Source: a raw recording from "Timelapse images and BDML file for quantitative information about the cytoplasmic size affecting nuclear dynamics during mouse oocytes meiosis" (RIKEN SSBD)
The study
Mouse oocytes with normal, experimentally halved or doubled cytoplasm were followed through meiosis I by 3D confocal time-lapse, to test how cytoplasm size affects the acentrosomal spindle (one without centrosomes) and chromosome alignment.

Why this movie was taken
It is the collection's one recording of a Sycp3 knockout oocyte; no change of cytoplasm size is recorded. Magenta is chromosomes (H2B-mCherry); green is kinetochores (2mNeonGreen-CENP-C). The spindle is unlabelled, so its orientation is unknown. The field is about 30 µm across (0.119 µm per pixel), around the chromosomes and smaller than the cell. Each frame is a maximum projection of 17 planes 1 µm apart, lightly smoothed, with one fixed contrast per channel, so depth is lost. There are 541 frames. The interval, duration and time of nuclear envelope breakdown are not given. The deposited segments were joined and reversed to play forward, a direction inferred from the meiotic stages. Whole-field shifts may be the microscope re-centring.

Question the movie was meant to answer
How do the chromosomes and kinetochores behave over time in a Sycp3 knockout oocyte during meiosis I?

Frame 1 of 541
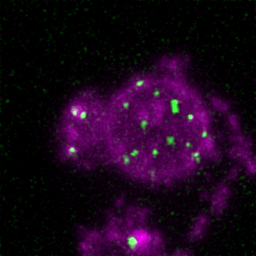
This mouse oocyte is still in prophase I arrest, or only just leaving it, with chromatin decondensed. H2B-mCherry marks diffuse chromatin rather than separate chromosomes, much of it forming a shell about 12 µm across, probably wrapped around the nucleolus as in other fully grown oocytes. Looser lobes and strands of chromatin extend away from it. CENP-C marks roughly twenty centromere foci scattered over the shell and lobes. Mouse centromeres lie at chromosome ends, and several foci sit on or beside dense chromatin, probably pericentromeric heterochromatin. There are fewer foci than the 40 homologous centromeres expected, so some are probably clustered, overlapping in projection or outside the field.

Normally, Cdk1 activation breaks down the nuclear envelope and condenses 20 bivalents, homologue pairs held by crossovers and sister cohesion. Microtubules build a spindle without centrosomes, and the two kinetochores of each bivalent attach to opposite poles and stretch it.

SYCP3 belongs to the chromosome axis that supports pairing and recombination in the fetal ovary. In other work, oocytes lacking it have fewer crossovers and sometimes unpaired univalents, which cannot balance tension between poles. The movie can test whether every chromosome pairs, aligns and segregates; pairing cannot be judged yet.

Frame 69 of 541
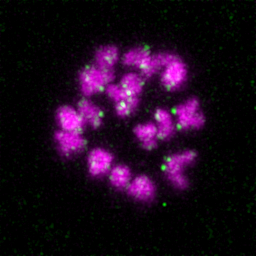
The oocyte has resumed meiosis: its chromatin has condensed into separate chromosomes, probably after Cdk1 and condensin activation. The shell persists at about 12.5 µm through frame 38 while large CENP-C clusters resolve into finer foci, so centromeres begin separating first. It then collapses abruptly, to about 6 µm by frame 41, and loosens into brighter, knotted chromatin by frame 46. So sudden a collapse fits loss of the nucleolus and envelope breakdown near frames 39–41, though neither is labelled. H2B brightens mainly because the DNA is packed more tightly.

By frame 69 the chromosomes have untangled into roughly fifteen compact bodies spread around a mostly hollow space, about 18 µm across. In other mouse oocytes, chromosomes move onto the surface of a growing microtubule ball in early prometaphase, and that is probably happening here. Several CENP-C foci face inward with arms pointing outward, as expected if microtubules lie inside.

Some bodies carry two or more foci, but overlap in projection prevents telling bivalents from univalents.

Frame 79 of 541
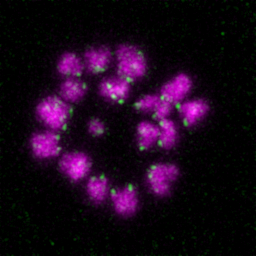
The chromosomes are spreading outward and separating into an early prometaphase ring, which widens from about 18 to 21 µm with roughly seventeen bodies now distinguishable. The V-shaped chromosome has become more compact, consistent with continued condensation. CENP-C foci now line the inner faces of most bodies, with arms outward. This strengthens the idea that a growing microtubule mass pushes the arms out while holding kinetochores near its surface, as in the "prometaphase belt" of other mouse oocytes. Several bodies show two inward foci, some 1–2 µm apart, probably the homologous kinetochores of bivalents. They lie side by side along the ring, so opposite-pole stretching is not evident here.

One small, dim body emerges from beside its neighbours around frames 72–74 and then sits alone inside the ring, carrying CENP-C. It could be a univalent, as loss of SYCP3 might produce, or a bivalent seen end-on or partly outside the 17 µm stack, now shallower than the ring is wide.

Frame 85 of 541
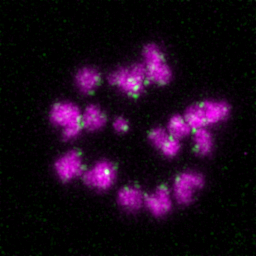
The chromosomes have stopped spreading and are now shifting relative to one another. The ring stays about 21 µm wide, but its even spacing breaks into groups separated by gaps. One rounded chromosome slides inward past its larger neighbour by about 3 µm and comes to lie beside the small body. Two others overlap into one mass, and the opposite cluster rearranges. Such unequal movements cannot be explained by the field shift alone; they probably reflect motors and short-lived microtubule contacts moving chromosomes over the microtubule mass, perhaps as it turns or deforms. Overlap in depth contributes to the apparent clustering.

Most visible CENP-C foci still face inward, and no bivalent is clearly stretched between poles, so stable biorientation is not evident.

The small body remains dim and about 2 µm wide, now usually showing one main CENP-C focus at its inner edge. That fits a univalent with paired sister kinetochores, though a bivalent seen end-on or cut off by the stack remains possible.

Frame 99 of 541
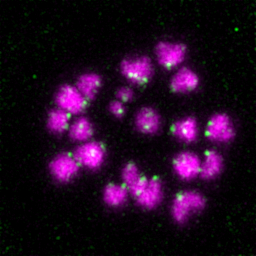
The chromosomes keep moving over what is probably a microtubule ball, still without aligning or sharing a pole-to-pole axis. The groups seen earlier loosen, leaving about twenty bodies distinguishable in a ring still about 22 µm wide. One medium-sized chromosome separates from a large neighbour by frame 94 and travels about 5 µm over the centre. Its two CENP-C foci, 1.5 µm apart, fit a bivalent gliding across the near or far face of the ball.

A second small, dim body also emerges around frame 94, with one main CENP-C focus. It and the first come from about 4 to 2 µm apart. Two similar bodies strengthen the univalent reading, since a failed crossover leaves two partners, but their being homologues is a guess. The count does not settle it: twenty bivalents would give 20 bodies, nineteen plus two univalents 21.

An elongated chromosome joins the ring's edge with its foci about 3 µm apart, perhaps an early stretched bivalent.

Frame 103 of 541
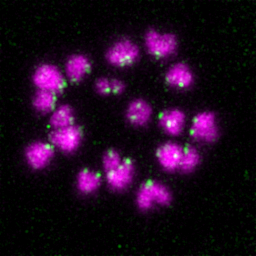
The chromosomes are still moving together over what is probably a shared microtubule ball, without aligning. Once the common drift is discounted, the ring of about 22 µm appears to turn by several degrees: chromosomes on opposite sides shift in opposite directions. A shift of the field cannot do this, so either the ball or the whole oocyte is turning. Smaller movements continue on top of it, with one cluster opening gaps of about 1 µm as its members regroup.

The two small bodies part from about 2 to nearly 3 µm, then return to side by side, their CENP-C foci about 1 µm apart and facing the same way. Their common axis swings much further than the ring turns. Visibly separate chromatin, one main focus each, still favours two univalents, but their staying together leaves a loosely joined small bivalent possible.

The elongated body now overlaps a neighbour, so its apparent 3 µm stretch may have included another chromosome's foci; stable biorientation remains unproven.

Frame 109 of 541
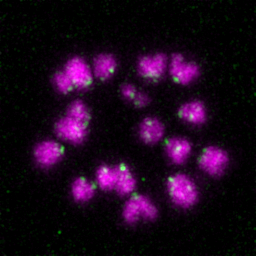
The chromosomes are being carried round together, so they probably sit on one cohesive microtubule ball rather than each gliding alone. After allowing for drift, the turn begun earlier continues by a further 15–17°, while the ring keeps nearly the same width. The medium chromosome over the centre turns with it almost exactly, keeping its two CENP-C foci, so its motion here needs no separate transport. Rotation of the whole oocyte would look the same, as there is no cytoplasmic landmark.

Local rearrangement adds to this: two neighbouring chromosomes slide into overlap, while chromosomes in another cluster come to lie side by side. Most kinetochores still face inward, often as side-by-side pairs, with no common stretching axis, so biorientation remains unproven.

The two small bodies travel with the ring but swing about 35° overall, staying roughly 2 µm apart. Their persistent pairing keeps a loosely joined small bivalent as plausible as two neighbouring univalents.

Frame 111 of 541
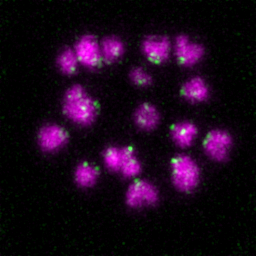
The chromosomes remain in early prometaphase, but the collective turning has almost paused. Apart from a shared drift, chromosomes on opposite sides keep nearly the same relative positions and the ring keeps its width, so any turn is at most a degree or two. The steady rotation noted earlier is therefore intermittent.

Individual movement continues. The medium chromosome over the centre moves away from its nearest neighbour, from about 3.8 to 4.9 µm, while that neighbour stays with the ring. It must now be gliding separately, probably through motors or brief microtubule contacts. Its two CENP-C foci briefly appear as one and then part again, which fits a bivalent tilting in depth. Two overlapping chromosomes elsewhere also pivot around each other.

The two small bodies, 2 µm apart before, now appear as one compact body with its CENP-C toward the centre. They may have closed up or turned end-on in depth. Staying together through this modestly favours a small, loosely joined bivalent, but two univalents remain possible.

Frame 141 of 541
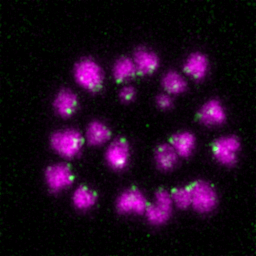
The chromosomes are now rearranging mostly as individuals, still in prometaphase and unaligned. The ring stays about 22 µm across, but shifts around it fit no single rotation, suggesting local motors or microtubule contacts dominate over turning of the whole ball. The medium chromosome leaves the centre, passes a brighter one around frame 121, and settles beside another across the ring, its CENP-C foci turning on the way. Several overlapping masses resolve into separate chromosomes.

The two small bodies stay about 1.5–3 µm apart until frame 136, then separate to about 4.4 µm with no visible chromatin between. Each carries one main CENP-C focus, so two univalents are now the better reading. About 21 bodies are distinguishable, matching nineteen bivalents plus two univalents, though overlap makes the count provisional.

The brighter chromosome is elongated, with CENP-C foci near opposite ends about 2.5–3 µm apart since frame 131. It may be a bivalent beginning to stretch, but most kinetochores still face inward without a common axis.

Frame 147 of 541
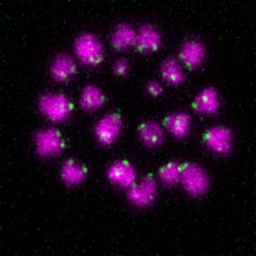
The chromosomes are turning together again, so collective rotation dominates once more after a stretch of mostly individual movement, as expected if they ride one microtubule ball. After discounting the shared drift, the ring turns steadily by about 6–7° at constant width, though the whole oocyte could still be rotating.

Individual motion, up to about 1 µm, adds to this. The medium chromosome leaves the neighbour it had settled beside, going from 2.6 to nearly 3.7 µm apart by frame 144, so that contact was brief. Its two CENP-C foci now lie across its body, about 2 µm apart.

The bright elongated chromosome keeps foci 2.5–3 µm apart while swinging about 20°, which supports a stretched bivalent. These two chromosomes point along quite different axes and most others face kinetochores inward, so no bipolar axis is evident.

The small bodies stay 4.4–4.7 µm apart, supporting two univalents. One now shows two close foci, possibly its sister kinetochores.

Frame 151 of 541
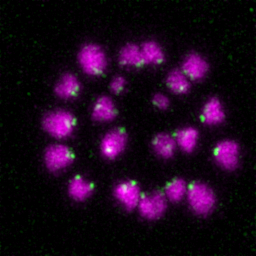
The collective turning has nearly paused again, and a few chromosomes move on their own, still in unaligned prometaphase. After allowing for the shared drift, the ring turns only about 1° and keeps its width. Most individual movement falls between frames 148 and 149. The medium chromosome slides about 1 µm and closes on the neighbour it had left, from 3.4 to about 2.4 µm, before parting slightly. Another inner chromosome shifts the same way and one small body moves oppositely, while the elongated chromosome between the first two barely moves. Tilting of the whole ball does not easily explain this, so local motors or brief microtubule contacts are likelier.

The small bodies separate from 4.6 to about 6 µm, then return to 5.5, further supporting two univalents. All 21 bodies can now be told apart, as nineteen bivalents plus two univalents would give. The close foci seen on one have not stayed distinct, so they say little about sister kinetochores.

The elongated chromosome keeps foci 2.8 µm apart, consistent with sustained tension, but there is still no common axis.

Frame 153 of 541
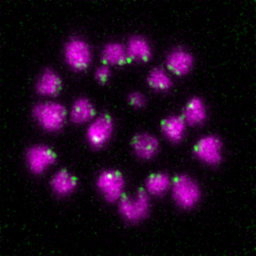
The chromosomes keep exchanging neighbours over what is probably the microtubule ball, still in unaligned prometaphase. After allowing for the shared drift, the ring keeps its width and barely turns, while individual chromosomes move up to about 1 µm. The medium chromosome and its neighbour part again, mostly by frame 152, from 2.8 to 3.9 µm. That neighbour closes on a ring chromosome instead, from 4.4 to 3.2 µm. Repeated short contacts like this suggest no stable attachment holds them, though tilting in depth may add to the movement.

One ring chromosome now shows a clear V, with CENP-C at each inward tip, about 2.2 µm apart. Because mouse centromeres lie at chromosome ends, this is probably a bivalent whose homologues are joined near their far ends by a crossover. So pairing has succeeded for at least some chromosomes without SYCP3.

The small bodies stay 4.6–5.5 µm apart, still favouring univalents. The elongated chromosome keeps its foci about 2.8 µm apart, without a shared axis.

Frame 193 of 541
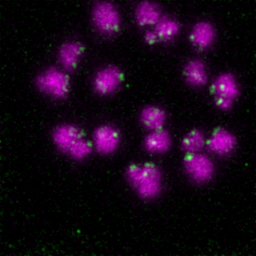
The chromosomes are still in unaligned prometaphase, but two probable univalents now clearly behave independently. The two small bodies stay 4–5 µm apart until frame 166, then part steadily to about 11.5 µm with no visible chromatin between them. One stays with its ring neighbours. The other leaves the centre, passes one chromosome and reaches another at the ring's edge by frame 193. Around frames 153–161 each carries only about 1.1% of the H2B signal, while every other body carries at least 3%. That is half what the smallest mouse pair, chromosome 19, should contribute, so two unlinked chromosome 19 homologues are the best reading, though sequence identity is untested.

Other chromosomes also keep changing neighbours. Judged by brightness, the medium chromosome and its former partner swap places between frames 166 and 173, then separate to about 4.7 µm. Another inner chromosome passes the elongated one and crosses toward the partner. Motors or brief microtubule contacts probably drive these moves.

The elongated chromosome keeps its CENP-C foci about 3 µm apart, supporting a bivalent under tension, but the ring stays about 22 µm wide and no shared axis forms.

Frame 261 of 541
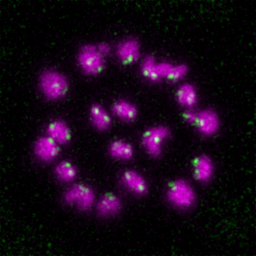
The oocyte is still in prometaphase, but its chromosomes now show a first hint of order. They keep shuffling until about frame 238, with the centre nearly empty at frame 227. By frame 250 five bodies occupy it, at least some drawn in from the ring, and by frame 261 the innermost have closed up. Tilting of the microtubule ball could contribute. Larger chromosomes dominate the surrounding ring, still 21–22 µm wide, perhaps because longer arms feel more outward push.

The five inner bodies each show two CENP-C foci, about 1.3–2 µm apart, on axes within roughly 30° of one another. This is the first suggestion of a shared pole-to-pole direction. Most ring kinetochores still face inward, however, and no plate has formed, so biorientation remains unproven. The previously stretched chromosome cannot be followed confidently throughout.

Two small bodies now sit beside different ring chromosomes about 13 µm apart, supporting unlinked univalents, though both were not continuously visible. Only one shows clear CENP-C.

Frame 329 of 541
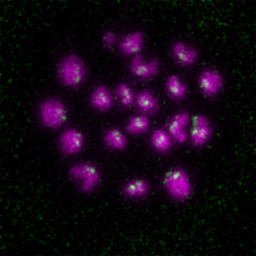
The bivalents now share an axis more strongly, as expected when opposite poles begin to form, but that axis is not yet stable. The agreement hinted at by frame 261 strengthens through about frame 303, with most CENP-C pairs pointing nearly the same way and typically 1.5–1.7 µm apart at frames 279–295. The axis then swings by some 70–80° by frame 318. The chromosomes' overall arrangement turns less than about 10° in the plane, so the pulling direction has probably shifted rather than the whole group simply turning.

Meanwhile the ring becomes a filled disc. The centre fills mainly by frame 306, and by frame 329 about nine mostly smaller bodies occupy it, with the largest at the rim and the overall width still about 20–21 µm. In other cells too, large chromosomes tend to lie at the plate's edge. By frame 329 the CENP-C pairs draw together to about 0.9 µm. Bivalents may have turned end-on or lost stretch; projection cannot decide, so the disc is not good evidence for a face-on plate.

One probable univalent passes to the outer side of its ring neighbour by frame 306, then overlaps it again. The other, dim one reappears about a third of the way round the rim, some 15 µm off. Neither joins the centre.

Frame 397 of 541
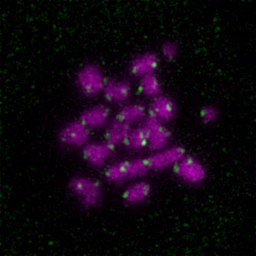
The spindle has become bipolar enough for most bivalents to biorient. By frame 340 many CENP-C pairs have moved from chromosome centres to opposite ends, and by frame 352 many bivalents share one in-plane axis, as if pulled toward opposite poles. By frame 397 several pairs are 2.5–3 µm apart, and one very elongated bivalent reaches about 4.5 µm, so its crossover link is holding under tension. Neighbours kept much of their arrangement from frame 329 to 340, so the pairs probably came under stretch along a new axis without the whole group tilting by 90°.

The main group narrows along this axis from about 21 to 14–17 µm, but alignment is incomplete: two stretched bivalents lie end to end, and a large rim chromosome remains off to one side.

Both probable univalents lie outside the group, about 9 µm apart. One makes repeated excursions: it stands outside at frames 337 and 352, returns by 374, then leaves again to 5–6 µm from its nearest neighbour. The other shifts along the axis on the group's flank. This fits unbalanced attachment without a partner's opposing pull, though the first one's CENP-C faces the group.

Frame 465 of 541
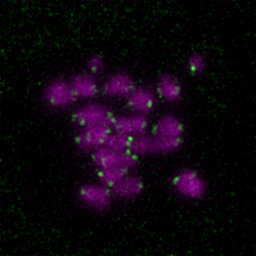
The spindle keeps most bivalents under tension but still cannot gather them into one plate, and no homologues have visibly separated. CENP-C pairs stay at opposite ends of many bivalents, often 2–3 µm apart, and their shared axis turns by about 15°, so the spindle or whole oocyte has probably rotated. From frame 442 one end of the group narrows to a column roughly 5–6 µm across, the start of a plate, while chromosomes elsewhere remain spread along the axis.

One probable univalent crosses to the opposite polar side by frame 408, then shifts back and forth along the axis, nearing the middle at 442 and moving out again by 454. This fits unstable attachment, its pull unbalanced by a partner. The other stays on its original side, approaching the group at 420 before withdrawing to about 4 µm from its nearest neighbour.

The large rim chromosome is left some 5 µm outside. At frame 465 both its CENP-C foci face the group, about 2 µm apart, so it is probably a bivalent that has not bioriented.

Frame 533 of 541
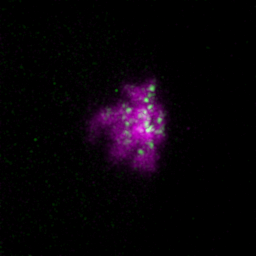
The oocyte enters anaphase I around frames 512–514, although its bivalents never formed one plate. By frame 510 they are stretched along a common axis, the large rim chromosome has rejoined the group, and both probable univalents lie about 5 µm apart on the same flank, near the middle of the spindle. Mouse oocytes respond only weakly to a few crossover-less or misaligned chromosomes (PMC3898714), which could explain why these did not prevent division.

The sets are about 16 µm apart by frame 517 and 20 µm by 522, with CENP-C leading poleward, arms trailing and one chromosome lagging in each. This fits separase cleaving cohesion along the arms and resolving crossovers, so many homologues have separated.

The univalents behave differently. From frame 514 one splits into two bodies that move to opposite sets, each with roughly half the H2B of the other univalent, which stays whole and joins one set. The first has therefore probably divided into sister chromatids pulled to opposite poles, leaving this pair split 3:1. Such predivision is known for univalents in aged mouse oocytes (PMC4507009).

At frame 526 the view recentres on the three-chromatid set and the other passes out of the field. By frame 533 the visible set is a mass about 10 µm across, as expected in telophase. Polar body extrusion is unseen.

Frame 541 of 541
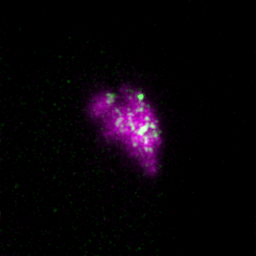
The chromosome set still in view keeps gathering after anaphase I, probably in telophase I or early in the move toward meiosis II. Between frames 533 and 541 its arms draw in on the side away from most kinetochores, and the mass narrows from about 9 to 7 µm while staying 11–12 µm long. CENP-C foci crowd together, some merging into a cluster about 1.5 µm long. Probably spindle microtubules are drawing the kinetochores together, though tilting of the set would look similar. The chromatin stays condensed, as in other mouse oocytes, which pass to meiosis II without rebuilding a nucleus.

One rounded lobe with its own CENP-C remains distinct at the edge. It stays where the chromosome that lagged behind this set came in, so it is probably that chromosome joining late.

Overall, most homologues paired and many visibly separated without SYCP3, but one pair stayed as two probable univalents. One probably divided into sister chromatids in anaphase I and the other went whole to this set, so this set probably holds an extra chromatid. Whether the other chromosomes segregated equally, and whether a polar body formed, remain unknown; one oocyte without a control cannot attribute the delays to SYCP3 loss.

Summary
Times are frame numbers, because the interval is unknown. The oocyte starts in prophase I, with chromatin probably wrapped around the nucleolus (frame 1). That shell collapses abruptly at frames 39–41, and H2B then marks compact chromosomes. By frames 79–85 they form a ring about 21 µm wide, kinetochores facing inward and arms outward, probably on the surface of an unlabelled microtubule ball. Motors or brief microtubule contacts probably drive the neighbour exchanges that follow, with spells of collective turning (frames 99–109 and 141–147). Bivalents begin to share an axis from about frame 250, most clearly at 279–303, but it then swings and their stretch is no longer visible by 329, when the centre has filled. From frames 340–352, CENP-C pairs move to opposite ends of many bivalents along a shared axis that lasts, as expected when a spindle becomes bipolar and pulls homologues against their crossovers. The group narrows but never forms one complete plate. Anaphase starts around frames 512–514 and two sets separate with kinetochores leading, so many homologues have come apart. One set leaves the field at frame 526; the other compacts to frame 541 without decondensing.

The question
The movie answers most of it. Most chromosomes behave as bivalents: paired CENP-C foci and a V-shaped chromosome (frame 153) indicate successful pairing, and stretching (frames 352–510) indicates delayed but widespread biorientation. Two small bodies, close together at frame 103, lie about 11.5 µm apart by frame 193. Each holds about 1.1% of the H2B signal, half of what the smallest mouse pair, chromosome 19, should give, so they are very probably its univalents. They wander outside the main group (frames 397–465), as univalents do in other Sycp3 knockout oocytes (PMC4507009). At anaphase (frames 514–519) one splits and sends half to each set, while the other goes whole to one set. Overlap, lost depth and cropping hide whether the remaining chromosomes segregate equally. One oocyte without a control cannot show that SYCP3 loss caused any of this.

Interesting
1. One probable univalent divides in anaphase I as sister chromatids would, while the other stays whole, a probable 3:1 split. Sister kinetochores of the first probably attached to opposite poles. I am confident of the splitting and fairly sure it separates sisters. Chromosome-specific labels and tracking of sister kinetochores in 3D would test it.

2. Anaphase begins without a complete plate and with both probable univalents outside the group at frame 510. The checkpoint may tolerate, or be satisfied by, their attachments. I am confident about the misalignment, but not the cause. Imaging MAD2 and securin, with wild-type controls, would test this.

3. The ring turns in bouts, by about 15° over frames 103–109, then nearly stops. The microtubule ball may rotate as one body, but so may the whole oocyte. I am fairly sure of the turning and unsure of its source. Labelling microtubules and the cortex, then inhibiting kinesin-5 or actin, would separate these.

4. Larger chromosomes mostly occupy the rim while smaller ones fill the centre (frame 329). Outward push may grow with arm length. I am moderately sure of the pattern, since projection hides depth. Measuring volume against 3D position, with and without the chromokinesin KID, would test it.

